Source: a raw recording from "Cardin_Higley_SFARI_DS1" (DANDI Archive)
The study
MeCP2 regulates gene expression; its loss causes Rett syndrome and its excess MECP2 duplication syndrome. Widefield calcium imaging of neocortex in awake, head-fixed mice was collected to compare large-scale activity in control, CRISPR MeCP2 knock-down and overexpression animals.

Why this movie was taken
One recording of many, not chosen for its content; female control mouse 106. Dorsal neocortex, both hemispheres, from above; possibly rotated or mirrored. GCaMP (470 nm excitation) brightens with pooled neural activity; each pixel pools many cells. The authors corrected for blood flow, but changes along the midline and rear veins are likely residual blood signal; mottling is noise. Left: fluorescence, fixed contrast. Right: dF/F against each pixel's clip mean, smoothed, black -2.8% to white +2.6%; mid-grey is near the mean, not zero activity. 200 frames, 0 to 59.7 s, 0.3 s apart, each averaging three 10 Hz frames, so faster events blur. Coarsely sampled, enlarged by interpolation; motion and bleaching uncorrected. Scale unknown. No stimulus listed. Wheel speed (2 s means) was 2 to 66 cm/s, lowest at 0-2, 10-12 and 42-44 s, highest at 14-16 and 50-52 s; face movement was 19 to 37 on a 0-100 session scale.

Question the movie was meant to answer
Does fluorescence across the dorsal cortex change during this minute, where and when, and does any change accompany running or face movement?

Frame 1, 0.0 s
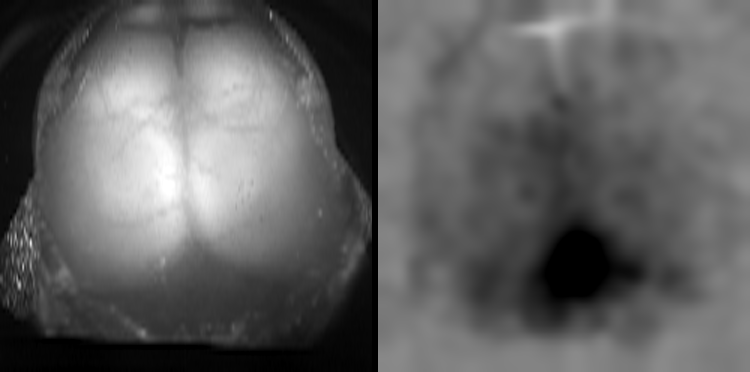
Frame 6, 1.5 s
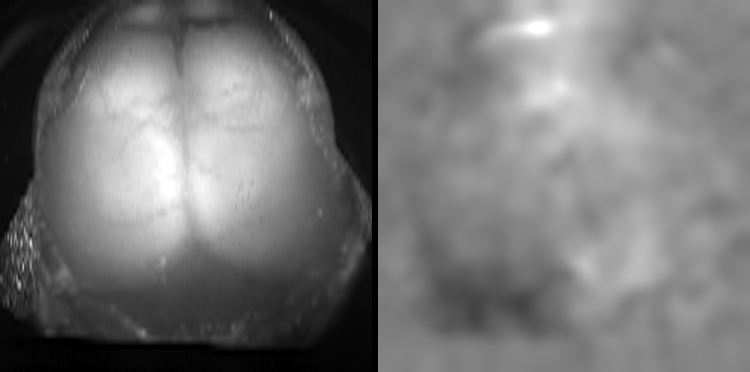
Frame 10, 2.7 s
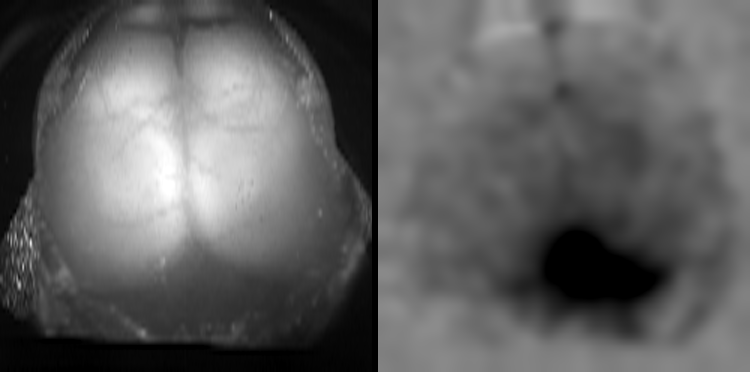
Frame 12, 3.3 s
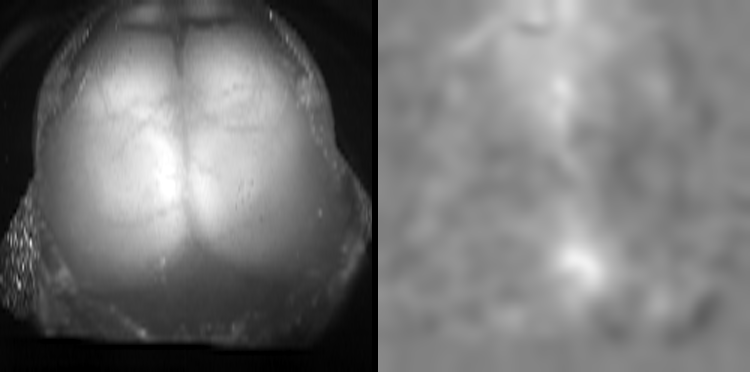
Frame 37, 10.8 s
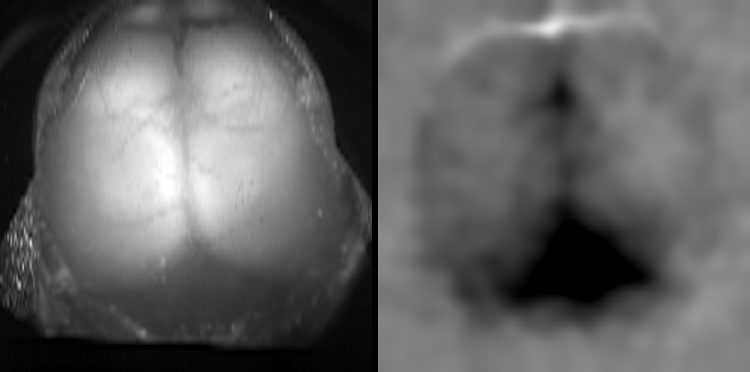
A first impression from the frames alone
The front and rear ends of the midline drainage often change in opposite directions. Seen: the frontal border is bright while the rear confluence is dark at 0.0, 2.7, 10.2 to 11.7, 25.5, 27.0, 52.8, 53.1, 54.3, 56.1 and 57.9 s. The reverse holds at 16.8, 19.8, 35.4, 45.9, 49.2, 51.0 and 51.6 s. Exceptions exist: both are dark at 13.5, 13.8, 21.6, 41.1 and 47.7 s, and both are bright at 39.0 s. The notes treat the two ends separately. Inference: a small front-to-back slide or pitch of the brain would brighten one steep border and darken the other. Blood moving between rostral and caudal drainage routes could do the same. If this is motion, it gives a per-frame movement marker that could be regressed out before comparing MeCP2 groups. I picked the pattern from selected frames, so it may be weaker across all 200.

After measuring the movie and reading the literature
Front and rear midline signals show no fixed seesaw
The front edge and rear vein junction of one mouse's imaged brain sometimes brighten and darken oppositely, but over the whole minute this is no more than chance, and across six recordings the two ends opposed each other in two, moved together in two and were unrelated in two.

What could not be tested comes first. No blood-reference channel is provided, out-of-plane tilt cannot be measured, and the veins are identified only by position. The cause of these signals is therefore inferred.

The first reader saw the frontal border and the rear vein junction change in opposite directions, and suspected a sliding brain or blood shifting between drainage routes. The chosen frames are mostly as described: 17 of 19 listed opposite frames have opposite signs.

The rule does not hold beyond chance over 200 frames. The two ends correlate at +0.20, or -0.12 after lateral-cortex signal is removed. On unclipped fluorescence the values are -0.01 and -0.20 (p=0.31). There is a leaning towards opposition: every region placement is slightly negative, and 62 strong frames are opposite against 35 same (p=0.17). It comes from the last quarter (-0.58; p=0.11 allowing for four quarters). An antiphase component of half a standard deviation would have been detected; a weaker one might be missed.

Across six recordings the sign is not fixed. Two are negative: mouse 02, strongly, with a broad cortical front-rear division in an animal that never ran; and the knock-down mouse, whose front end is uncertain. Two are positive: mouse 105, and this same mouse's other clip, though that clip turns negative in its second half. This clip and mouse 03 show no relation.

A slide in the image plane has the right sign but not the size. About one display pixel is needed; vessels moved 0.015 px, perhaps 0.04 px after allowing for coarse sampling. Small sideways vessel shifts do correlate with the rear signal (-0.33), but removing registered shifts leaves the front-rear relation at -0.29, no weaker. These signals should not be treated as an image-shift marker for comparing MeCP2 groups.

The steadiest result is ordinary. The rear signal rises with running in 4 of 4 running recordings from three mice, one of them with uncertain orientation (r 0.57 to 0.87; 0.47 to 0.81 after cortex removal). The front follows inconsistently. Less absorbing blood in a dural or draining vein would do this, and such responses are published, as is blood-related brightening at running onset with little motion. Changes within 0.3 s are fast for blood, leaving compression, imperfect correction or underlying tissue open.

Clip-mean subtraction, display of selected frames and slow signals can together produce an apparent seesaw. No source paper was found. I conclude that the proposed rule is mainly frame selection, with nothing established as new.

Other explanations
1) In-plane front-back slide (about 3%). For: right sign; +1 display px rearward predicts front -0.94%, confluence +2.33%. Against: observed SDs (1.23%, 1.88%) need 0.8-1.3 px; vessel dy SD is 0.015 px, predicting 0.01-0.03%. A 0.1 px injection was recovered as 0.102; with simulated coarse sampling recovery was about 40%, so perhaps 0.04 px, still about 20-fold too small. Fixed cement/head-post is equally still. dy vs front-minus-confluence r=-0.10. dy in listed opposite frames -0.0075+/-0.0057 and +0.0054+/-0.0070, same-sign -0.0039+/-0.0040 px. Measurements that lean towards motion: vessel dx vs confluence r=-0.33, vessel dy vs confluence +0.19, local front-region shift estimates vs front up to -0.61, rear-region dy vs confluence -0.58. The vessel shifts are too small to make the signal, the regional estimates are contaminated by the intensity change itself, and removing vessel shifts makes the front-rear r more negative (-0.29), not weaker.
2) Out-of-plane pitch (about 6%): not testable here; predicts a consistent opposition, not seen in the main clip or in the same mouse's other clip.
3) Blood exchanged between rostral and caudal drainage (about 8%): predicts a negative relation in the same mouse; rec_16170840 is positive overall.
4) Neural front-rear division (about 8% for the main clip): fits mouse 02's broad map, not the border- and vein-shaped foci here.

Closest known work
Nearest: PMC11931294 (opened in passages). Locomotion causes an early fall of total haemoglobin in large draining veins near the sagittal sinus and in meningeal veins of awake mice. Same: vein-specific change with running, distinct from cortex. Differs: spectroscopy over barrel cortex, no rostral-versus-caudal comparison.
PMC4181491 (opened): most dural vessels constrict in running mice while pial vessels dilate, with diversity between vessels. Differs: two-photon diameters.
PMC12119086 (opened in passages): GFP brightens about 1% at locomotion onset, attributed mainly to vessel changes; brain motion was detectable but small with different kinetics; it suspects the sagittal sinus contributes separately from local vessels. Differs: no front-rear comparison.
Left as new: nothing established.

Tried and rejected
Right-panel traces alone (confluence clips; repeated on left panel). Lagged correlation -0.33 to +0.07 with no clear zero-lag trough. Slow components r -0.29 to -0.35 and fast -0.07 to -0.15, none significant. Removing wheel speed leaves r -0.20 (main), +0.54 (rec_16170840), +0.79 (mouse 105). Shift maps fitted to dF/F gave 0.12 px dy and 17% of spatial residual variance in main, far above registered motion, so they probably absorb real rear signal. Frontal cortex vs confluence is negative after cortex removal (-0.31, p<0.005), but frontal cortex lies inside the removed regressor, which can force a negative sign. No duplicate frames. Processing: signs are set by each pixel's clip mean, display of about 50 chosen frames favours striking ones, and cortex removal can bias partial r negative; 0.3 s averaging could alias breathing or heartbeat, but only 5% of confluence power lies above 1.2 Hz. Prior correction of the authors' data could also change vein amplitudes or remove motion; not testable here.

